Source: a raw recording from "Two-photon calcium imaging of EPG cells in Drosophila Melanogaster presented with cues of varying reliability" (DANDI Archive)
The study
The authors image EPG neurons, the head-direction (compass) cells of the Drosophila central complex, in head-fixed flies walking on an air-supported ball with a visual stripe and/or wind as direction cues. They ask how cue reliability shapes the head-direction signal and how cues are combined and learned.

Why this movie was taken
It is one of many recordings in the collection, not chosen for what it shows. Adult female fly 62 (60D05/GCaMP7f) sees a bright stripe rotating in open loop, independent of her turns; its speed, direction and position are not in the file. Two-photon imaging of the protocerebral bridge, which runs across the frame; each half maps the full circle of directions. GCaMP7f brightens with calcium. Top: fluorescence, mean of 12 planes, so depth is lost. Bottom: rise above each pixel's 20th percentile, where leftover brain movement also shows. Motion-corrected in plane (up to 6.8 raw px), smoothed, fixed contrast, rotated 90 degrees, possibly mirrored; no bleaching correction stated. 138 frames, two volumes averaged each, about 0.22 s apart, 0 to 29.88 s; scale not recorded. Ball heading (to 27 s) changes little until about 9 s, then drifts to about -300 degrees.

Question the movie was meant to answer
How, if at all, does EPG activity in the bridge change over time while the stripe rotates and the fly turns?

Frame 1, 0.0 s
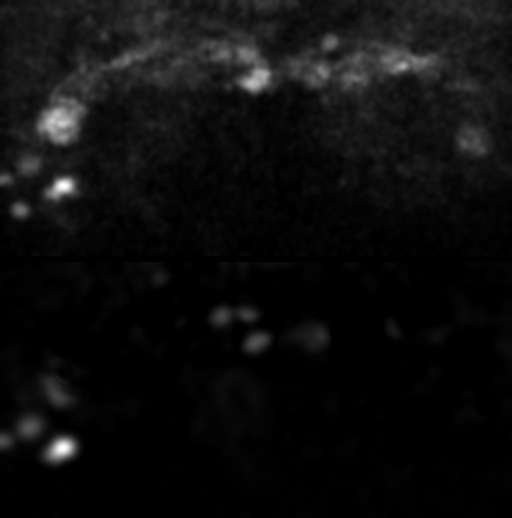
EPG neurons are the fly's compass cells. Each has dendrites in one wedge of the ellipsoid body and sends an axon to one glomerulus of the protocerebral bridge, the arch of GCaMP7f-labelled neurites seen here. In other work, recurrent excitation and broad inhibition hold a single activity bump on the ring. The two bridge halves each carry a copy, so two bumps move together along the arch. Turning signals shift the bump, while visual inputs from ring neurons anchor it to cues. With the stripe rotating independently of the fly's turns, these two influences can disagree, so the recording can show whether the bump moves, and perhaps which influence it follows.

At the start, calcium is above baseline in patches flanking the bridge midline, stronger on one side, and at the lateral end of that same half; the far end of the other half shows little rise. Because each half maps a full circle, its medial and lateral ends represent neighbouring directions, so this could be one bump straddling the map's wrap point. The brightest rise lies in compact round bodies beyond the arch's lateral end, probably EPG somata or neurites, which should not be read as compass glomeruli. One frame cannot separate activity from residual motion.

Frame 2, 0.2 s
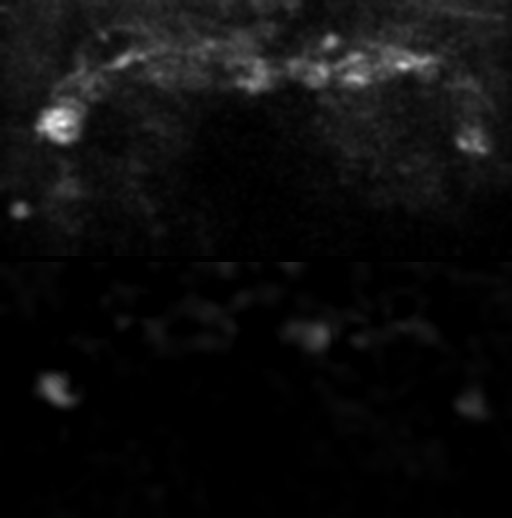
The brain probably shifted in depth between these two volumes, so most of this change should not be read as the compass moving. Three of the compact bodies beyond the arch's lateral end vanish from the raw fluorescence within 0.2 s, while a neighbouring one stays. GCaMP7f in a soma would not normally fall that far so quickly, and in-plane correction cannot fix axial movement. The medial patches on the same half lose their rise at the same moment, so the first note's stronger medial signal there was probably partly motion too.

The best candidate for compass activity is the pair that strengthens together: the axons just across the midline in the opposite half, and the lateral end of the first half. In known wiring these represent nearly the same direction, so they could be two copies of one bump near the map's wrap point. The other lateral end has also joined them, but this new signal arrived with the suspected shift, so later frames must confirm it.

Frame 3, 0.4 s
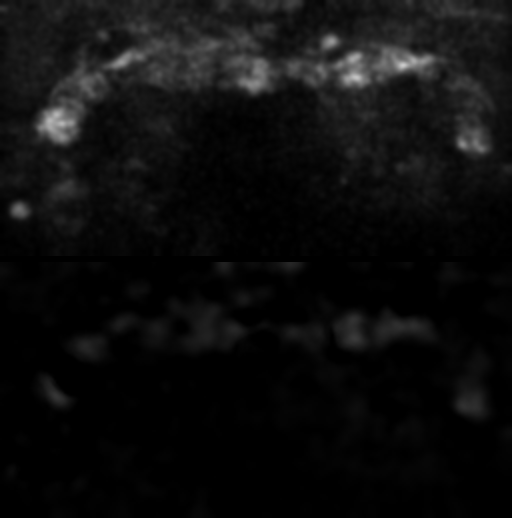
The bump may be starting a one-glomerulus step along the bridge, but depth motion could produce much of the same pattern. The rise fades just across the midline and appears in the next more lateral glomeruli of that half. In the other half, the lateral-end rise shrinks to a thin rim while a weak patch appears just medial to it. Those are shifts in the same direction along the arch, as two copies of one compass bump should make. The fly's heading barely changes now, so a real step would more likely be driven by the stripe than by turning, though its position is unknown.

Against a clean step, weak rises also spread through the middle of both halves, and faint outlines return beyond the lateral end, suggesting the brain is still moving axially. The lateral signal that was new at 0.2 s persists, making it slightly more credible as calcium. A real step should continue or hold in later volumes.

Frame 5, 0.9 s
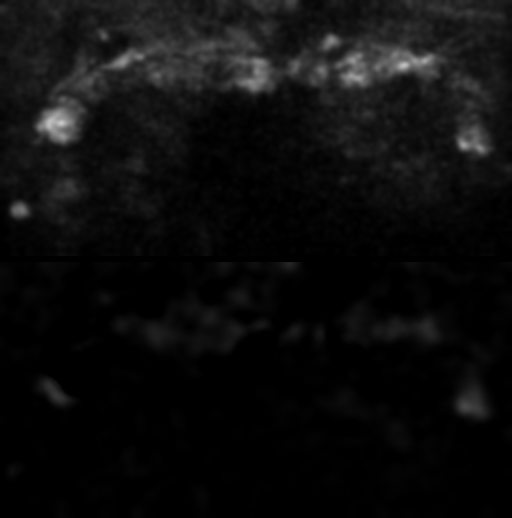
The possible forward step at 0.4 s does not hold. EPG calcium in the glomeruli it had reached fades in both halves over these volumes, so a brief step by a weak bump remains possible, but nothing advances further.

The lateral glomerulus that joined at 0.2 s has kept its rise through every volume since and is strongest at 0.7 s. In the opposite half, a faint broad rise runs along the middle of the arch and reaches the tissue near the midline, which in known wiring is the partner of that lateral end. A weak bump could therefore be lying on the other side of the map's wrap point, though the rise is too diffuse to form a distinct second copy.

The thin rim at the opposite lateral end dims and returns. The whole glomerulus behind it dims and recovers with the rim, and so do the axons just across the midline that share its direction. Its flicker is therefore probably partly calcium, not only motion at an edge.

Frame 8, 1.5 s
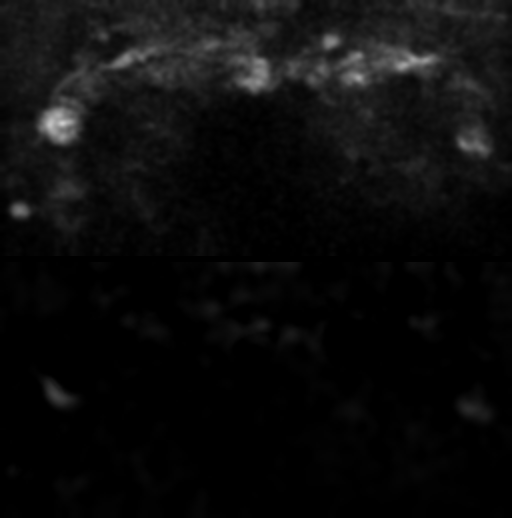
The compass signal stays weak over this half second and does not travel. The lateral glomerulus proposed as one edge of the bump loses its rise gradually, in both raw fluorescence and rise, and is weakest at 1.5 s. The weak band in the middle of the same half flickers, then mostly disappears. No glomerulus clearly gains calcium as these lose it, as a travelling bump would require, so there is no visible sign of the stripe dragging the compass along.

A weaker bump would fit a fly that is barely turning: in other work, EPG bump amplitude rises with the fly's rotational speed (PMC9729112). Her forward walking is unknown, though, and a depth shift could contribute. At the opposite lateral end, the thin rim dims and returns, but its glomerulus as a whole hardly changes. That glomerulus stays bright in raw fluorescence with little rise across its centre, so it probably has a high baseline from dense labelling or sustained activity, which this measure cannot separate.

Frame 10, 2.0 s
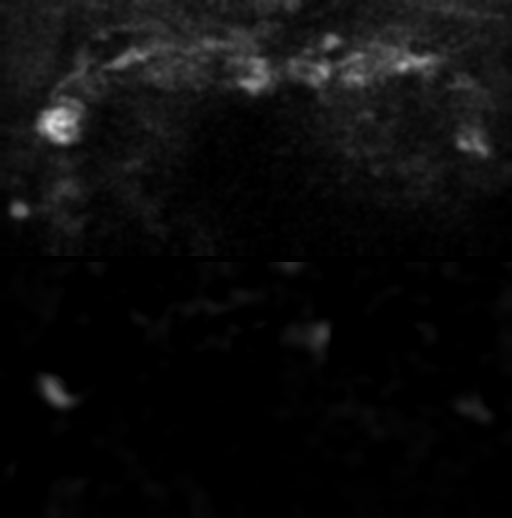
The compass bump may be re-forming near the map's wrap point, since calcium rises in two places that should be active together. In the half whose lateral glomerulus had been fading, EPG axons next to the midline brighten over two successive volumes, in both raw fluorescence and rise, while that lateral glomerulus stays weak. At the opposite lateral end, the rim strengthens by 1.7 s and holds, and the whole glomerulus behind it brightens with it. In known EPG wiring, the medial glomerulus of one half and the lateral glomerulus of the other represent nearly the same direction, so this pairing fits two copies of one bump.

The same pair brightened together at 0.2 s. The next glomerulus out from the midline dims in raw fluorescence, as it should if the bump has moved off it, although a depth shift could also contribute. With her heading barely changing, stripe input could be responsible, but the change is small and needs to persist.

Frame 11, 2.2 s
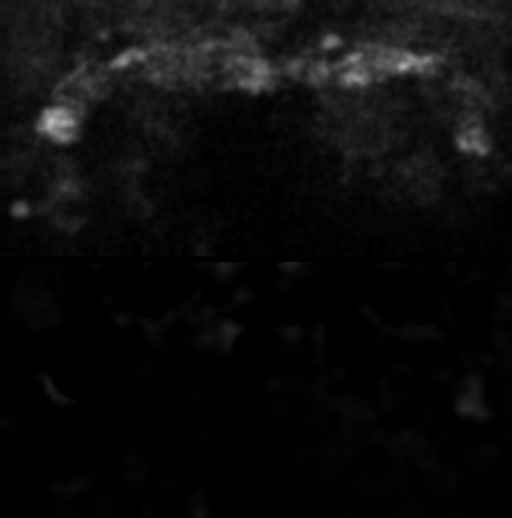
The compass bump that seemed to re-form near the map's wrap point does not persist. Both parts of the proposed pair lose calcium signal together: the medial EPG glomerulus dims in raw fluorescence and rise, and the crescent at the opposite lateral end shrinks to a thin rim. Joint loss could mean a weak bump collapsed, but so much decay in 0.2 s is fast for GCaMP7f. The texture also changes along much of the arch, so a depth shift probably contributes, and the 2.0 s pairing is now less convincing.

Meanwhile, the complementary pair gains slightly. The other lateral glomerulus, which had been weak, extends its rise toward the neighbouring arch, and a faint patch appears near the midline in the opposite half. These also represent neighbouring directions, so a small bump shift across the wrap point is possible. Both gains are faint and need to hold before they count as stripe-driven movement.

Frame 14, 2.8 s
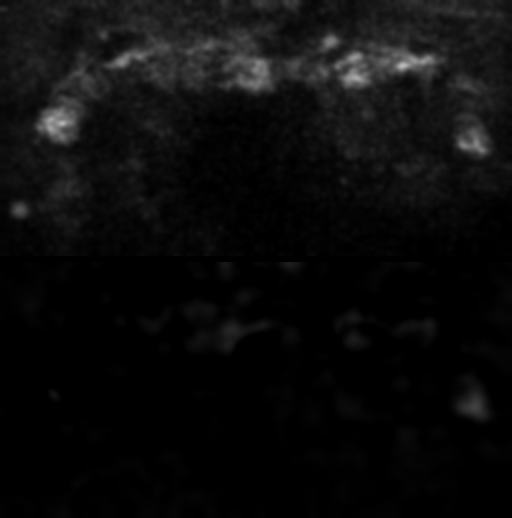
A weak compass bump now seems to be holding near the map's wrap point. The two faint gains seen at 2.2 s have both lasted through this interval. The lateral EPG glomerulus that had faded by 1.5 s brightens in raw fluorescence and rise, ending at its strongest since then. The medial patch in the opposite half also persists. Since these sites represent neighbouring directions, their joint persistence is better evidence for two copies of one bump than the brief pairing at 2.0 s. Recurrent excitation could sustain such activity while her heading barely changes.

The crescent at the other lateral end almost vanishes, consistent with a small shift of the bump across the wrap, though motion at that glomerulus's edge could explain it equally well. Against a clean bump, weak rises also appear in the middle and medial parts of the first half, and the medial patch extends as a thin edge, suggesting residual motion. No steady travel along the bridge suggests that the rotating stripe is dragging the bump.

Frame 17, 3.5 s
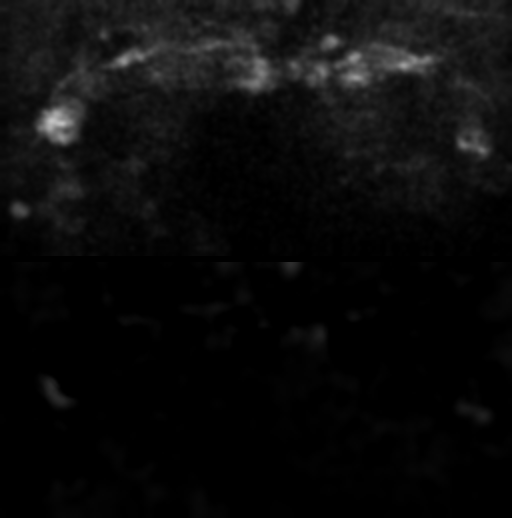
The compass bump may be crossing back over the map's wrap point, as calcium trades places between the two complementary pairs. The lateral EPG glomerulus that peaked at 2.8 s dims in every volume, in both raw fluorescence and rise, and the medial patch across the midline fades with it. From 3.3 s, the opposite lateral end regains its crescent as its glomerulus brightens in raw fluorescence, and axons just across the midline gain calcium. This is the same pair that was active at 2.0 s, so the bump proposed as holding at 2.8 s did not hold.

A handover over about 0.7 s suits GCaMP7f decay better than the abrupt earlier changes did. The pair has now brightened at about 0.2, 1.9 and 3.5 s, so its returns are roughly 1.7 s apart although her heading has not changed. Such spacing hints at a repeating outside drive, and the stripe passing is an obvious candidate, but three weak returns are few. Tilt is a weaker explanation here than at 2.2 s, since a body beside the brightening lateral end stays steady.

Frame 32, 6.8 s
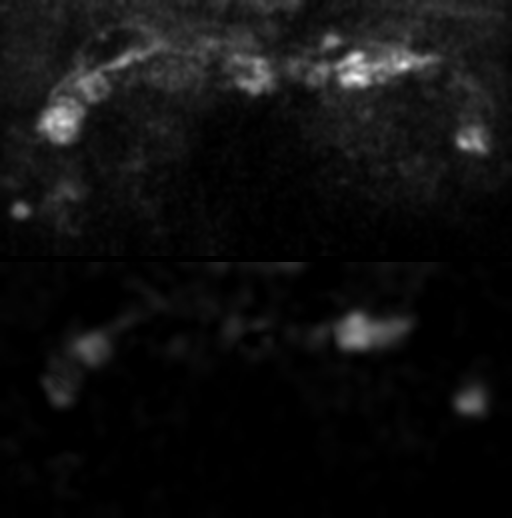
The compass now forms its clearest bump so far, in two matching copies. After the near-midline and lateral-end pair fades by about 4 s, the opposite lateral end holds a weak rise, and the second glomerulus from the midline flickers at 4.6 to 4.8 s. The near-midline and lateral-end pair returns from 5.5 s. By 6.1 to 6.3 s EPG calcium rises strongly in roughly the second and third glomeruli from the midline in one half and, in the other half, in the second from its lateral end. The copies sit about eight glomeruli apart, as two copies of one direction should in known EPG wiring. Both rise in raw fluorescence and fill whole glomeruli over several volumes, so motion is an unlikely main cause.

The bump therefore seems to step about one glomerulus in the same sense in both halves while strengthening. Heading barely changes, so a change in her walking or arousal may have raised the gain of the compass. The step itself comes about 1.7 s after the 4.6 s flicker at the same place, close to the spacing of the earlier handovers, so the stripe may be moving a bump that was there but faint.

By 6.8 s the copies dim and both lateral ends gain, one abruptly: perhaps a broadening or partial return across the wrap, or some depth motion.

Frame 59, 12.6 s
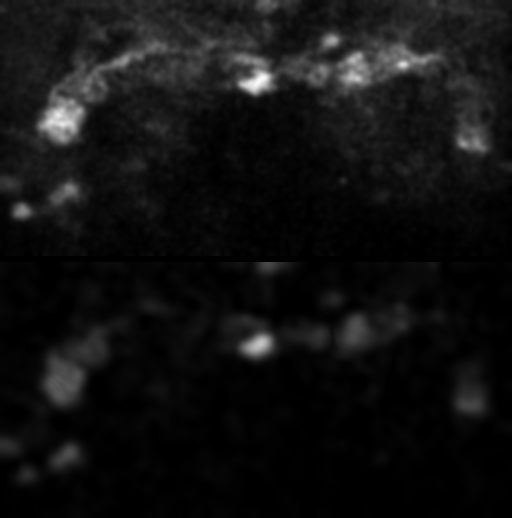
The compass bump is now rocking back and forth by about one glomerulus on a regular beat, with both copies moving together. EPG calcium leads in the near-midline and lateral-end glomeruli at 7.2 to 7.6, 9.2 to 9.6 and 11.1 to 11.6 s. Between these it jumps forward, to the second and third glomeruli from the midline in one half and the second from the lateral end in the other, at 7.9 to 8.9, 9.8 to 10.7 and 11.8 to 12.4 s. By 12.6 s it starts back again. Each cycle takes about 1.9 s.

The beat runs while her heading is flat before 9 s and keeps its spacing when she turns by about 60 degrees between 9 and 10 s. It therefore does not come from her average turning, though brief turns there and back would escape one heading value per second. A repeating stimulus suits it better: if each beat is one pass of the stripe, the bump is being pulled along and then let go, not carried steadily. At 11.8 to 12.4 s faint activity also appears farther along both halves, so a weak signal may continue round the map.

A step (about 45 degrees in known wiring) within 0.2 to 0.5 s is too large and too well paired to be tilt alone. A spot at the midline and the bodies beyond the arch brighten from about 7 s, so the plane is probably also drifting slowly.

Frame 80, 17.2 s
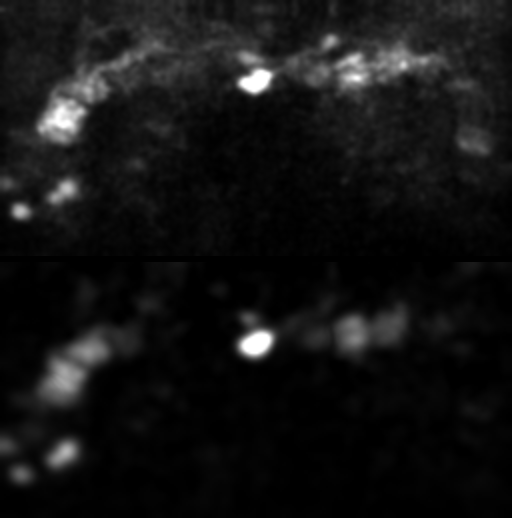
The compass bump keeps its beat over the same small stretch of the ring, now with larger forward swings. It swings forward at 13.7 to 14.2 s, back at 14.6 to 15.3 s, and by 15.5 s both copies have jumped forward again. They peak at 15.7 to 15.9 s in the second and third glomeruli from one lateral end and from the midline in the other half. The bump has slipped back by 16.6 s and starts forward again at 17.2 s. The larger body beyond the arch barely changes during these swings, although a smaller one dims somewhat, which supports neural activity with a little tilt.

The retreats have an order. At 13.1 to 13.3 and again at 14.4 to 14.8 s the opposite lateral end and the tissue near the midline in the other half brighten first. Only afterwards does the usual lateral-end glomerulus lead, at 13.5 and 15.3 s. Those sites lie on the far side of the wrap, so the bump either falls back two steps and returns, or a weak signal goes round the rest of the map.

The cycles still last about 1.9 s while she turns slowly, so a repeated pull from the stripe fits better than her own turning. The midline spot brightens and stays bright whichever way the bump leans, so it is probably not part of the bump.

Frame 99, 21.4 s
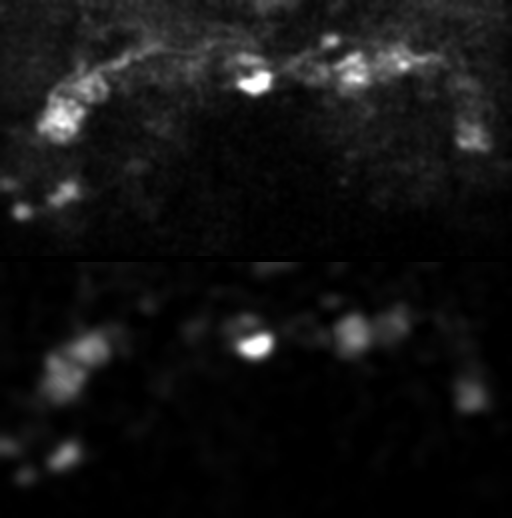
The compass bump goes through two more full cycles on the same stretch of ring and is partway into a third by 21.4 s. EPG calcium is forward, in the second and third glomeruli from the midline in one half and the second from the lateral end in the other, at 17.4 to 18.3 and 19.4 to 20.1 s. It is back in the lateral-end and near-midline glomeruli at 18.8 to 19.0 and 20.5 to 20.7 s, then forward again, more weakly, at 21.2 to 21.4 s. The midline spot and the bodies beyond the arch persist, so a plane shift alone is unlikely, though tilt may sharpen the fast drops.

Her heading has been drifting since about 9 s, yet the bump's preferred stretch does not drift with it, so turning signals are probably being opposed or only weakly integrated. At 21.4 s the opposite lateral end brightens although the bump leans forward. The same glomerulus brightened at 18.3 to 18.5 and at 20.3 s, each time as a forward swing was ending. It is therefore probably a regular phase of the cycle, perhaps the stripe direction passing through the rest of the map, rather than a competing bump.

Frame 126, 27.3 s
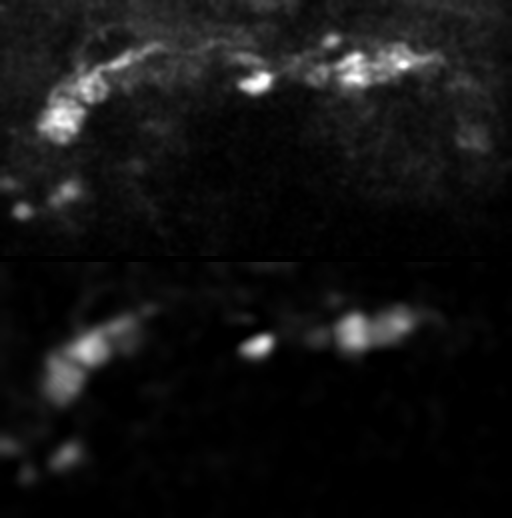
The compass bump still rocks over the same part of the ring, but its forward swing now reaches further. It first sits back for about a second, at 22.0 to 22.9 s. It then jumps forward at 23.1 s, slips back by 24.4 s, and jumps forward again at 24.9 s. From 25.1 to 26.0 s EPG calcium stays high in the second and third glomeruli from one lateral end and in roughly the second to fourth from the midline in the other half. Both copies then slip back, leaving mainly the lateral-end glomerulus and weak near-midline activity at 26.4 to 26.6 s. They recover by 26.8 to 27.0 s and lean back again at 27.3 s. The opposite lateral end, which had brightened as each forward swing ended, falls away after about 23 s.

Her fastest turning, roughly 70 degrees between 25 and 26 s, falls inside the longest swing, so turning might extend it, but one coincidence cannot show that. Heading has accumulated almost a full turn. That ends only about 60 degrees from its start, so final position is a poor test of tracking, but no strong bump appears at intermediate directions on the way. The beat persists through fast and slow turning, which favours the stripe as its source. The midline spot dims when the bump is far forward and brightens at 26.6 s, so my earlier claim that it is independent of bump position was too firm; slight tilt may link them.

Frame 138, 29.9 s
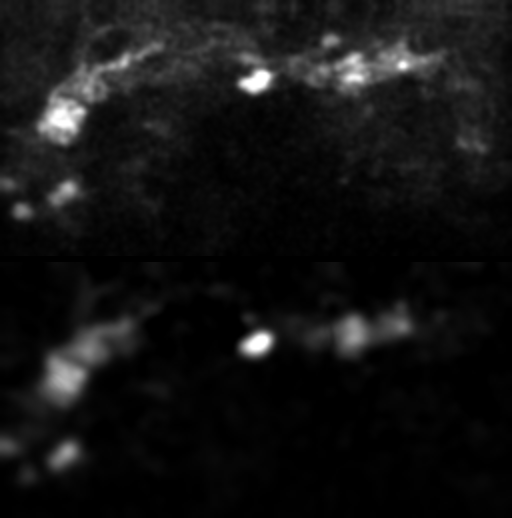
The compass bump ends the recording still rocking over the same stretch of ring, and this swing is lopsided: it jumps forward quickly and slides back slowly. By 28.1 to 28.4 s EPG activity has retreated mainly to one lateral-end glomerulus, with weaker activity nearest the midline in the other half. After a small recovery at 28.6 s, both copies jump about one glomerulus forward by 28.8 s. They then return gradually, and by 29.9 s the lateral-end glomerulus leads again in its half.

The jump comes about 2 s after the one at 26.8 s, on the same beat as earlier swings, so a stripe pass explains its timing better than a chance turn would. Ball heading stops at 27 s, so this cannot be tested here. Slow GCaMP7f decay could prolong the forward signal, but the lateral-end glomerulus also brightens gradually, suggesting real backward movement. That glomerulus loses its rise within 0.2 s at the jump, fast for this sensor, so slight tilt probably exaggerates it, although the larger body beyond the arch stays steady. The midline spot again dims during the forward phase.

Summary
EPG neurons carry the fly's heading estimate as one calcium bump, copied in each half of the bridge. In other work, recurrent excitation sustains it, turning signals shift it and visual inputs anchor it. Here the compass was weak for about 6 s. A clear pair of bumps, about eight glomeruli apart, formed between 5.7 and 6.3 s. From then to the end both copies swung together by about one glomerulus, forward and back, once every 1.9 s.

Comparing the whole movie strengthens the early events. The weak early handovers already follow roughly the same beat and, in most glomeruli, nearly the same phase, and matching sites on both sides of the midline brighten together. Only about three weak cycles support this. Depth shift still matters: the first volume lies in a different plane, a body beside one lateral end dims with it at 2.2 and 4.1 s, and the midline spot and bodies brighten slowly from 7 s. Fixed landmarks and background tissue do not follow the later beat, so tilt cannot be its main cause.

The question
Yes. EPG activity changes from weak to a strong, paired bump that rocks rhythmically. Forward swings peak near 6.4, 8.3, 10.0, 12.2, 14.0, 15.8, 17.6, 19.8, 21.2, 23.6, 25.3, 27.0 and 29.0 s.

Heading does not set this rhythm. It runs before she turns and continues through about 300 degrees of drift, while the strong activity never moves round the map with her. The stripe is the likeliest source. The same 1.9 s beat appears in three other open-loop recordings from the dataset (this fly again, and two others with different turning), but not in another fly's open-loop recording or in a closed-loop one. If one beat is one revolution, the stripe turns at about 190 degrees per second, which is a guess because its speed and position are not given. Brief turns are not excluded, since heading is known once a second.

The bump does not follow the stripe round smoothly. Strong activity stays on one stretch of the ring, so a fast cue probably tugs a bump that other inputs hold.

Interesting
1. The return may go the long way round. As forward swings end, the opposite lateral end often brightens before the usual lateral-end glomerulus, so a weak signal may circle the map once per beat. The order is modest here and clearer in this fly's other recording; falling back two steps could look similar. Aligning each glomerulus to stripe position, at several speeds and directions, would test it.

2. Swings tend to rise faster (about 0.3 s) than they fall (about 0.4 s), and the 25 s swing reaches furthest during her fastest turn. Sensor decay may explain the first, and over the clip turning speed does not predict reach. Finer heading data would help.

3. The midline spot appears near 7 s, drops out briefly, then dims when the bump is far forward. Slow plane drift with slight tilt seems likelier than separate activity. Single-plane data or a calcium-insensitive red marker would separate these.

